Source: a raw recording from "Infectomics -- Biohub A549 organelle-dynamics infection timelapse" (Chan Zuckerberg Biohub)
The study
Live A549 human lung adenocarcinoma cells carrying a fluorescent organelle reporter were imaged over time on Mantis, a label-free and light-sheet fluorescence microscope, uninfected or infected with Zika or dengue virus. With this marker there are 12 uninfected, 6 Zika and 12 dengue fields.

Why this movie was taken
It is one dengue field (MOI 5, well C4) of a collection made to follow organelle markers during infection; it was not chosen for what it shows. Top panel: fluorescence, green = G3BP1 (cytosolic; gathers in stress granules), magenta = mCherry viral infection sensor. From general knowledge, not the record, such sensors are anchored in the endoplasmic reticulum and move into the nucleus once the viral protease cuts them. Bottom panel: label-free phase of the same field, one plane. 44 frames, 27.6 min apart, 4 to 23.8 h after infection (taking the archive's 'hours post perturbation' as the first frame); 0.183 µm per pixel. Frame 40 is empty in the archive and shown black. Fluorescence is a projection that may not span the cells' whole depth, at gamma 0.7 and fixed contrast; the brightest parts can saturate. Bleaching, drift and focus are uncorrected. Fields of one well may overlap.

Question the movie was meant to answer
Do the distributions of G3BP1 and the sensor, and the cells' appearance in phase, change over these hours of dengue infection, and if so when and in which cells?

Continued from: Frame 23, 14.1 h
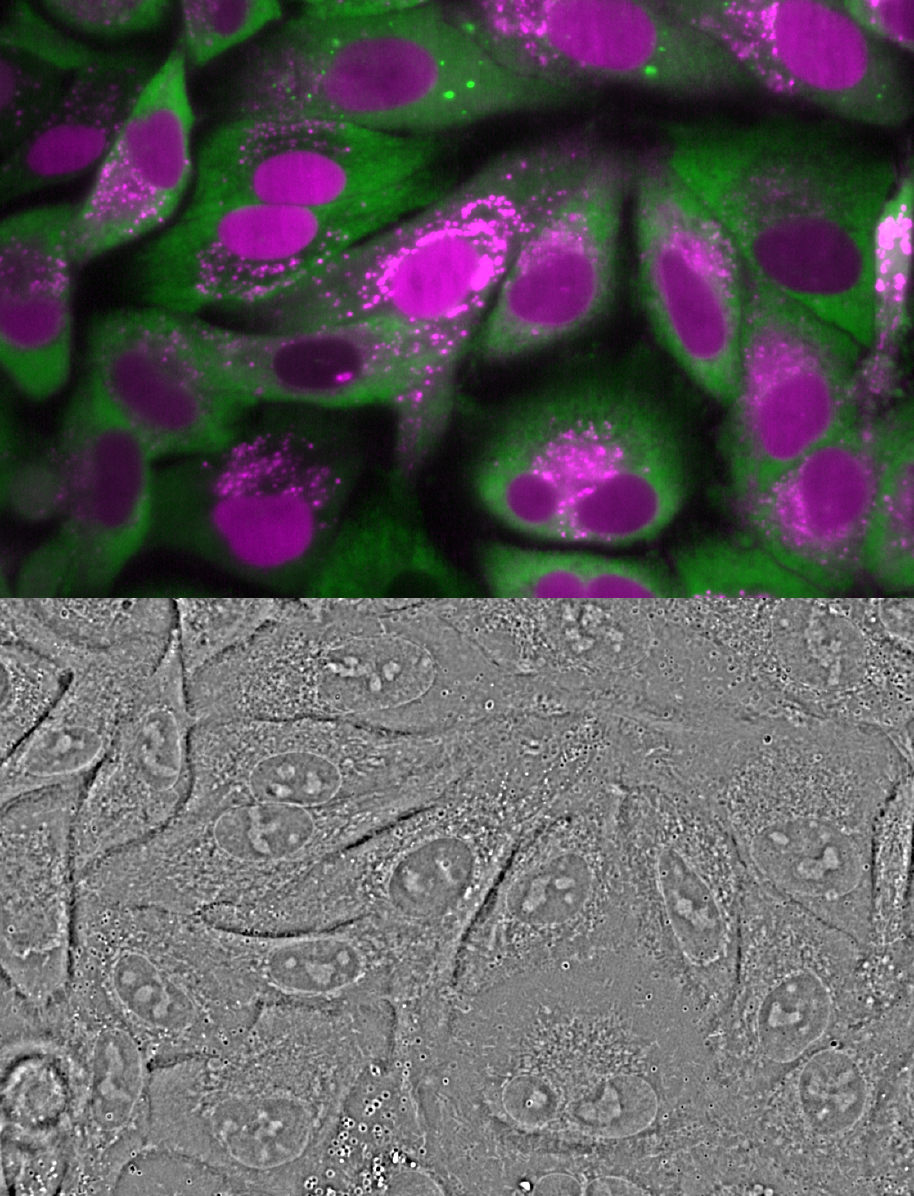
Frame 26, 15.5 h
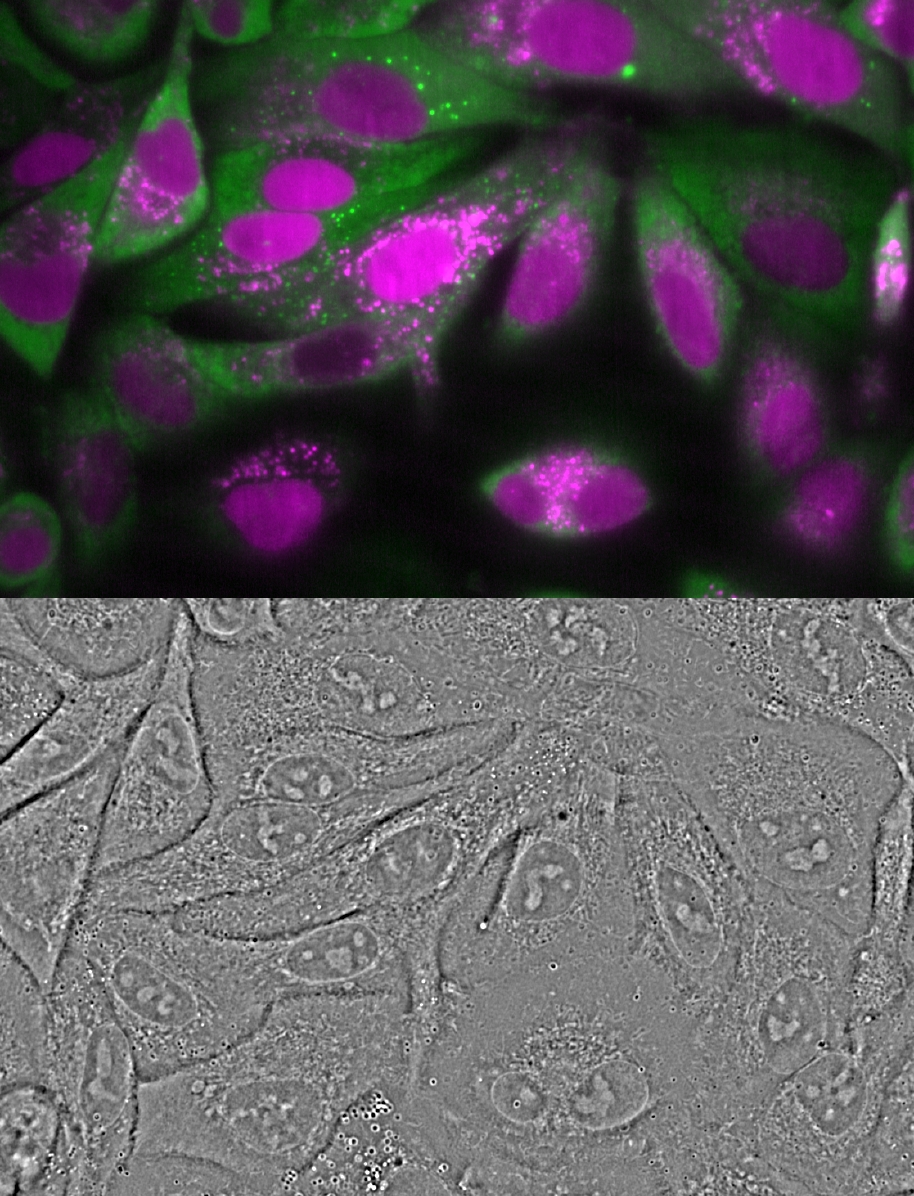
G3BP1 foci dip in one cell and then spread to the cells with the strongest sensor signal. The broad cell bordering the pair falls from about 15 foci at 14.1 h to 8 at 14.6 h, then holds about 17 at 15.1 h. Foci appear in the pair's cytoplasm by 15.1 h and beside the central cell's nucleus by 15.5 h, so the two readouts now overlap. The change begins before the largest depth shift, which blanks the binucleate cell's lamella at 15.5 h although phase shows it still spread. Translation may be stalling and recovering: in other work, stress granules oscillate during hepatitis C infection, and a few oscillate sporadically in dengue-infected Huh7 cells [PMC5225315]. Such a cycle is only one explanation, because RNase L bodies or foci hidden by depth could give the same counts.

The central cell's rear narrows into a thin tail by 14.6 h, and its perinuclear puncta arc loosens by 15.1 h, so the clustering is reversible. The round edge cell now shows a sensor-filled nucleus and cytosolic G3BP1, arguing against sustained mitotic arrest or lysis.

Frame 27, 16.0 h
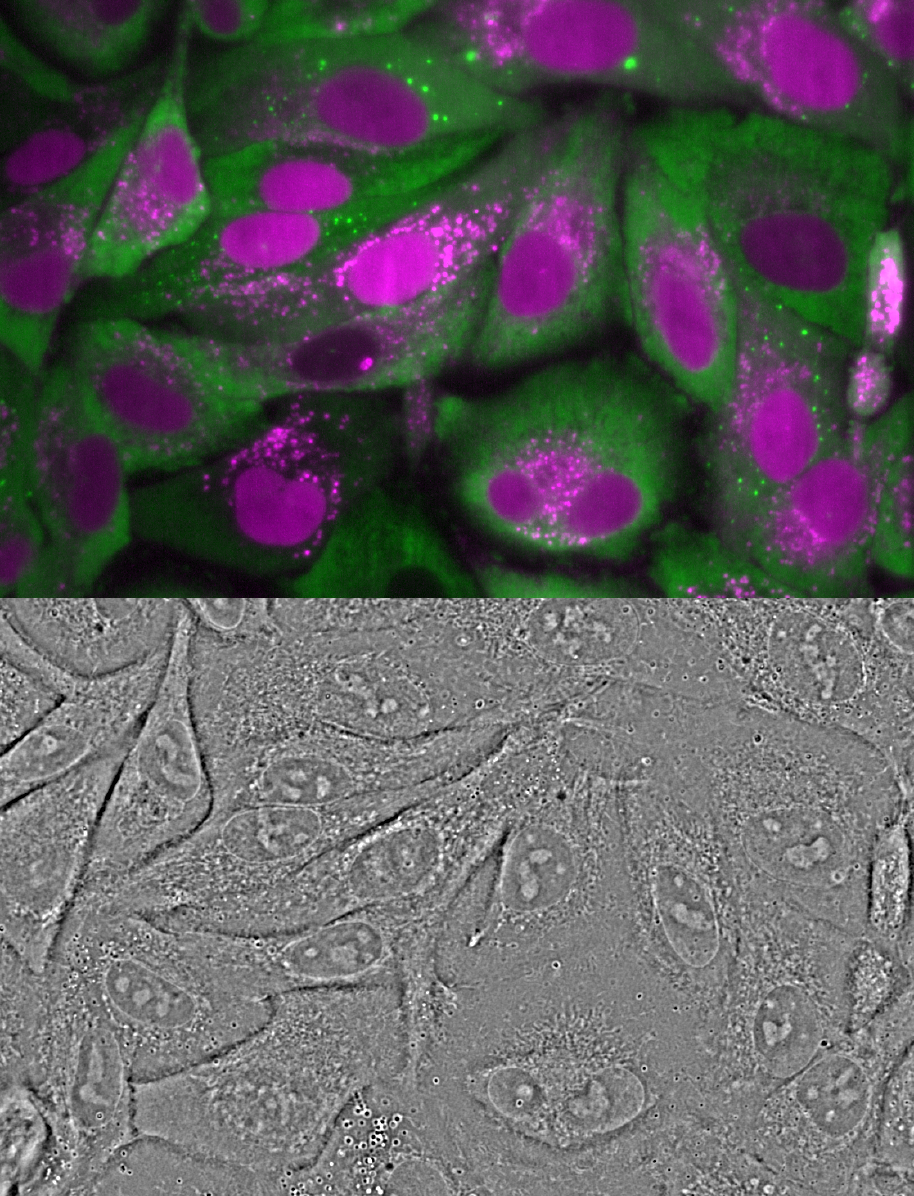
G3BP1 foci now appear in a second neighbourhood. They dot the cytoplasm around the upper of the two adjacent sensor-filled nuclei beyond the binucleate cell, while cytoplasm around the lower nucleus stays smooth. These nuclei belong to the daughters of the 9.5 h metaphase cell, so sisters can differ. The foci are probably new: the same cytoplasm was imaged and smooth at 15.1 h, although it was out of depth at 15.5 h. The binucleate cell's lamella returns with smooth G3BP1, confirming that its blanking was optical and that it lacks obvious foci despite its many sensor puncta. The broad cell keeps about 16 foci, whereas the fine foci in the pair and central cell thin out, by roughly half; the returning depth may account for part of that loss.

Nuclear sensor stays strong in the central cell and pair and weak in the triangular cell despite this depth reversal, which strengthens the case for cleavage over optical differences.

At the field's edge, a narrow, puncta-packed cell compacts, and a small spiky body rounds up just below it, where phase previously showed a continuous strip. Tail retraction, separation of two cells or early fragmentation could each explain this.

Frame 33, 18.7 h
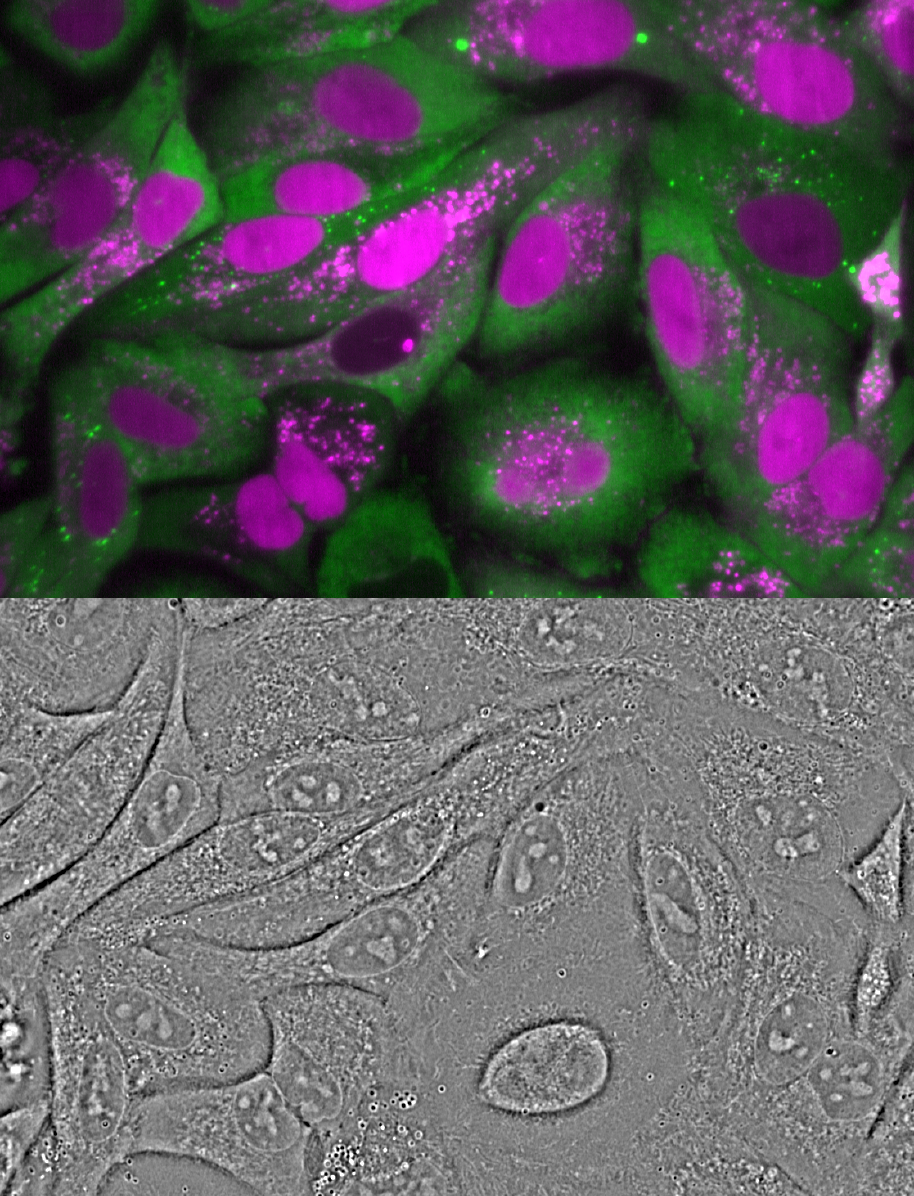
G3BP1 foci are turning over cell by cell. The broad cell bordering the pair declines from about 16 foci at 16.0 h to 6 at 17.4 h and a faint cluster beside its nucleus by 18.7 h, while the pair keeps some. The upper metaphase daughter, rich in foci at 17.8 h, is smooth by 18.7 h though its cytoplasm is still imaged. The flat cell near the puncta-packed edge cell, whose nucleus is sensor-dim, gains foci from 16.4 h, has a G3BP1 patch beside its nucleus at 17.8–18.3 h, and shows scattered small foci by 18.7 h. The lower daughter of the 7.7 h division, also sensor-dim, has foci from 17.4 h while its sister stays smooth, so foci do not require a strong sensor response; early infection or other stress could explain them.

Nuclear sensor strengthens in the central cell and several others while the triangular cell stays dark, consistent with spreading cleavage. Its nuclear sensor body now looks ring-like.

The low-G3BP1 cell beside the binucleate one rounds by 16.4 h, splits by 16.9 h and has respread daughters by 17.8 h.

The binucleate cell's body contracts again into a dome above its spread lamella. It had the same dome from 4.5 h to about 10 h, before the reporters changed, so doming alone is not evidence of stress. At one edge a cell turns blebbed and refractile at 18.3 h, perhaps beginning to die. The two puncta-packed edge bodies stretch back toward each other by 18.7 h, arguing against fragmentation.

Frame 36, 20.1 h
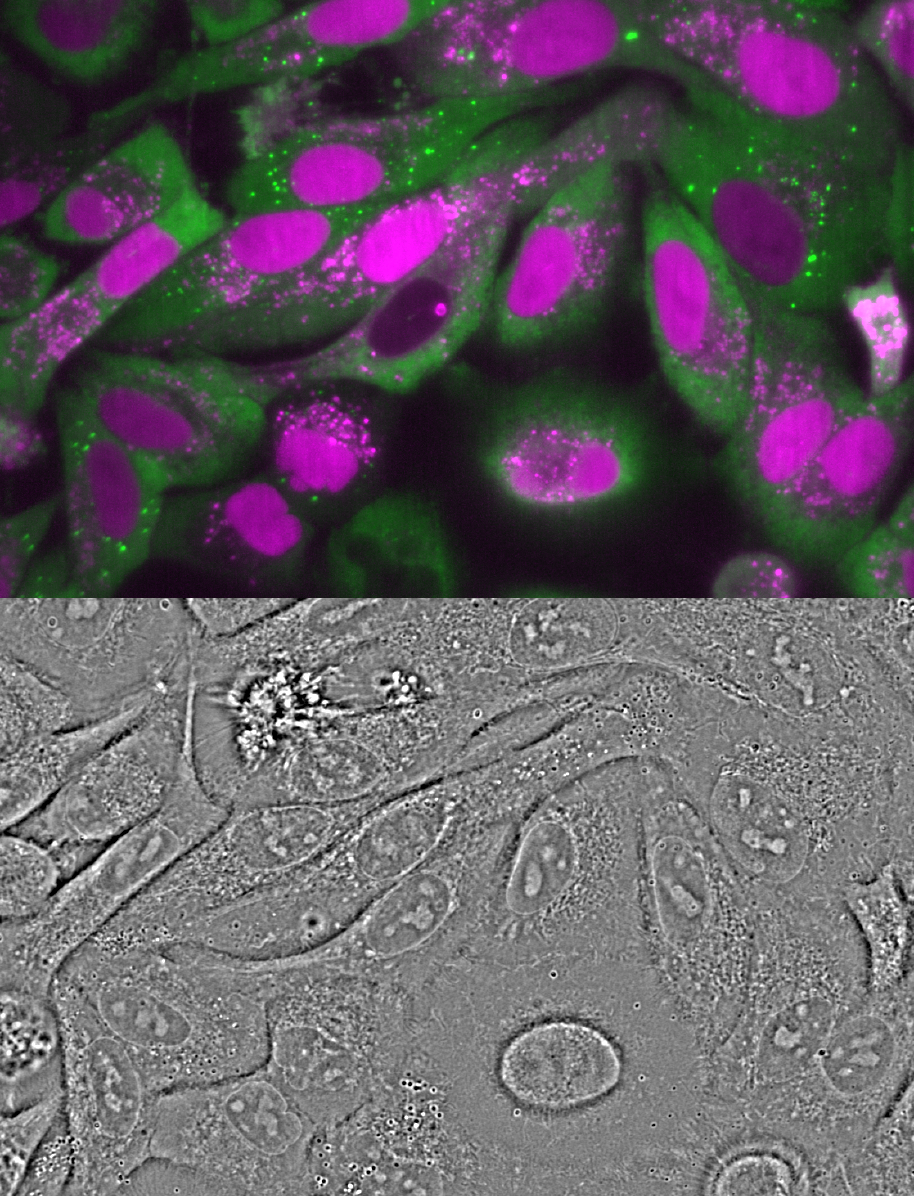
A cell dies in full view. The broad cell bordering the pair was spread and intact at 18.7 h, with a moderately sensor-filled nucleus and G3BP1 almost free of foci. By 19.2 h it has collapsed into a cluster of blebs, its nuclear signal gone, and by 20.1 h only shrunken debris on retraction fibres remains. This speed and fragmentation suggest apoptosis, perhaps from infection or a prolonged double-stranded RNA response, though neither cause is tested here. Nuclei with stronger sensor signal survive beside it, so sensor level alone does not predict death. The edge cell that blebbed at 18.3 h is now round and full of vacuoles, probably dying too.

The pair's upper cell, next to the dead one, gains many G3BP1 foci by 19.7–20.1 h.

Division continues: a sensor-positive cell beyond the pair rounds by 19.2 h and forms two daughters by 19.7 h. The two puncta-packed edge bodies rejoin by 19.2 h into one elongated cell, so they were probably one constricted cell rather than fragments. The binucleate cell stays domed with two sensor-filled nuclei, arguing against mitotic entry; its lamella, smooth when last imaged at 19.2 h, then darkens only in fluorescence, again from a depth shift. Another cell rounds at the field's edge, its fate unresolved.

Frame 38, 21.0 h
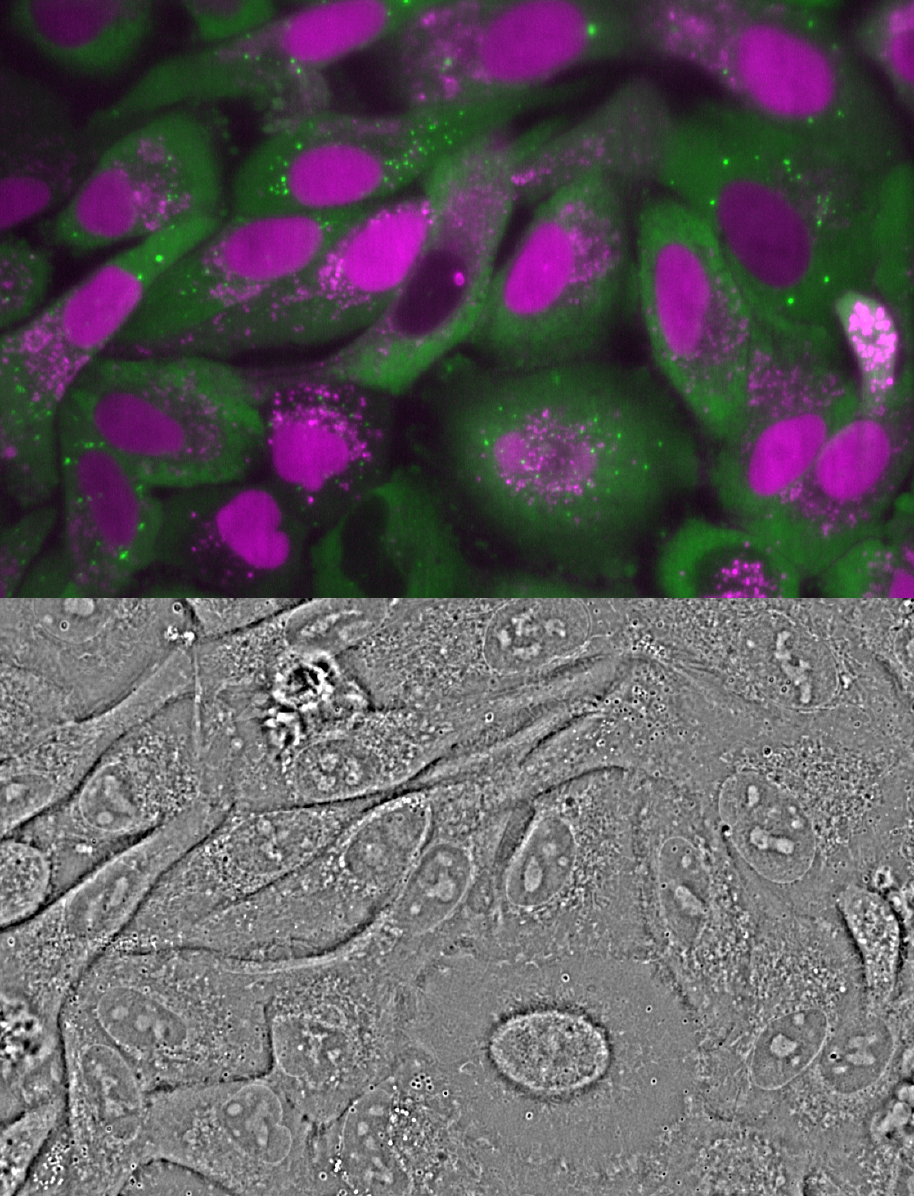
G3BP1 condensation now reaches the binucleate cell. Its spread lamella carries dozens of scattered foci at 20.6 h, fewer by 21.0 h. The same lamella was smooth at 19.2 h and out of depth until 20.6 h, so they formed within that window. The body stays domed without dividing or fragmenting, which argues against mitosis; it held this shape hours earlier without foci, so the dome and the foci need not share a cause. The pair's upper cell keeps its foci, while the large sensor-dim cell beyond the central cell shows fewer.

The triangular cell's nucleus moves up between the central cell and its neighbour, still dark although its cytoplasm carries diffuse sensor. That pattern suggests uncleaved, ER-retained sensor rather than simply low expression, though overlapping cells could add haze.

The dead cell's remains contract into a tighter clump, its smaller fragment no longer separate by 21.0 h. The vacuolated cell at the opposite edge from the puncta-packed cell, which began blebbing before that death, becomes irregular debris and probably dies too. The rounded cell beside the binucleate one respreads by 20.6 h, arguing against death; daughters cannot be counted at the border.

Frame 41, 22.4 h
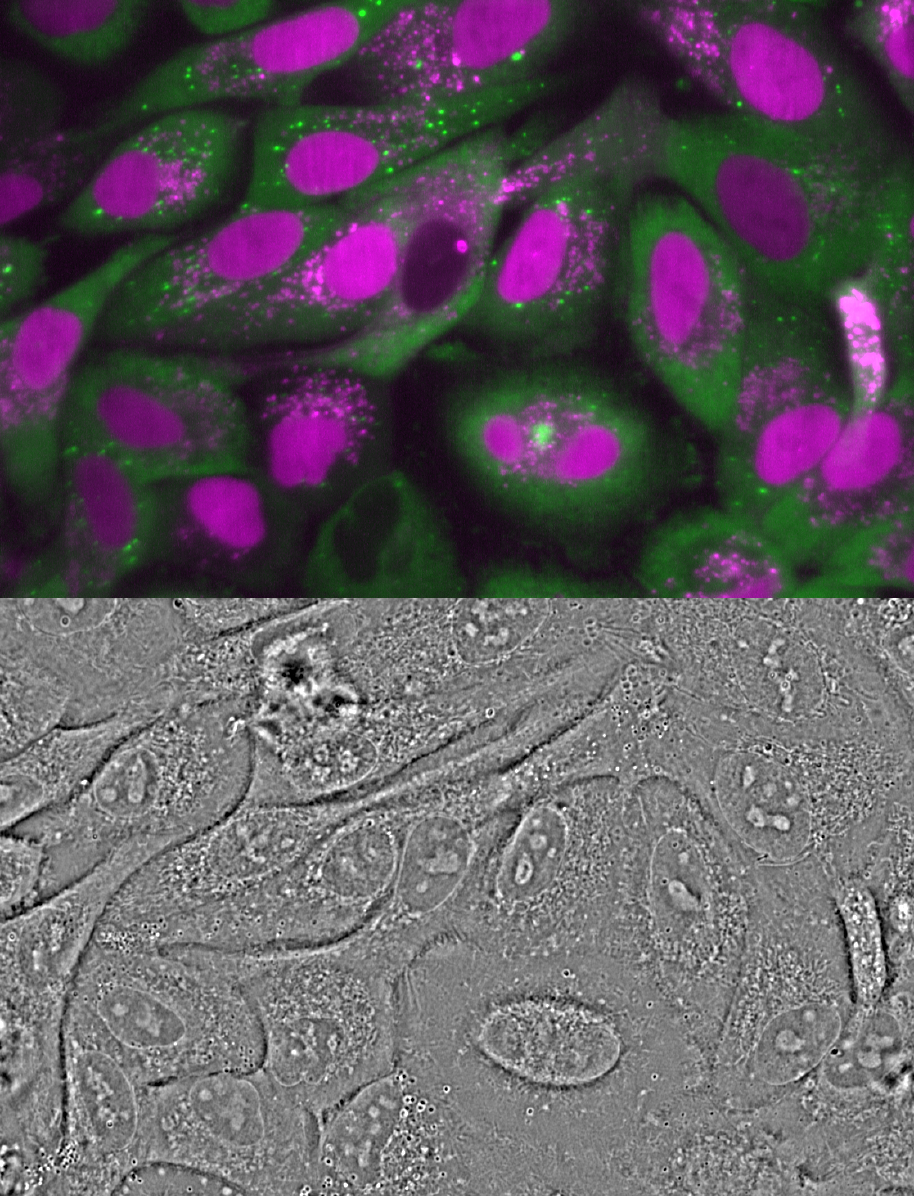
G3BP1 foci are spreading to more cells, and some may be coalescing in the binucleate cell. Its two sensor-filled nuclei resolve on either side of a G3BP1 patch, faint at 21.5 h and bright by 22.4 h. Elsewhere, small granules fuse as dynein carries them inward along microtubules, and the same may be happening around a centrosome here. The imaged depth has also risen into the dome, darkening the still-spread lamella, so the patch could be older or partly thick cytoplasm. Phase shows the dome lengthening without dividing or blebbing, so some nuclear separation is probably real.

The cell to the outer side of the pair's upper cell, a daughter of the 19.2 h division, was nearly smooth at 21.0 h and has many foci by 22.4 h; its nucleus also brightens, though depth may contribute. Foci also appear around the sensor-filled nucleus of the daughter beside the central cell, and return in the upper metaphase daughter, smooth since 18.7 h, a second cell whose foci come, go and come back. The pair's upper cell keeps its foci. The triangular cell's nucleus remains dark, so there is still no evidence of cleavage there.

The puncta-packed edge cell stretches into a narrow rod by 21.5 h, probably squeezed or elongating between neighbours.

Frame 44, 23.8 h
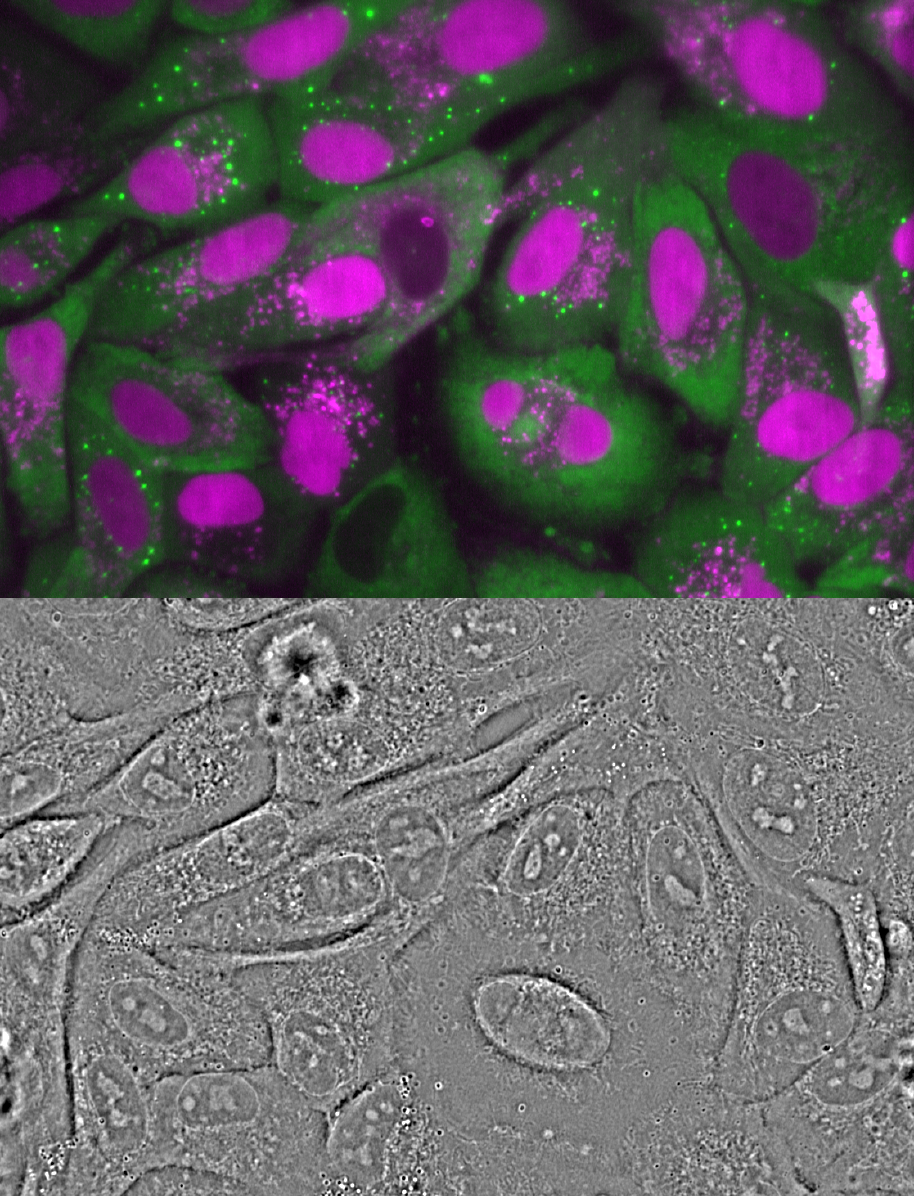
G3BP1 foci persist in many cells at the end of the recording, but the binucleate cell has lost its own. Its central G3BP1 patch stays bright through 22.9 h, weakens by 23.3 h and is only a dim haze by 23.8 h, when its lamella reappears without the obvious foci seen at 21.0 h. The imaged depth has fallen, so the patch may have been thick cytoplasm high in the dome, which weakens my coalescence reading. The dome itself neither divides nor blebs.

Foci are larger and brighter in the cell outside the pair's upper cell and around the nucleus of the daughter beside the central cell. They stay prominent in the sensor-dim lower daughter of the 7.7 h division, while its sister remains smooth. A spindle-shaped cell moving in at that edge also carries them.

The triangular cell's nucleus stays as dark as at 4 h beside strongly sensor-filled neighbours, despite the depth change, and its G3BP1 is smooth; it is probably uninfected or not cleaving sensor, so cleavage remains likely but uneven. The dead cell's remains round into compact spheres, while most cells keep intact nuclei and nucleoli. By 24 h, then, the reporters have changed far more than overall morphology.

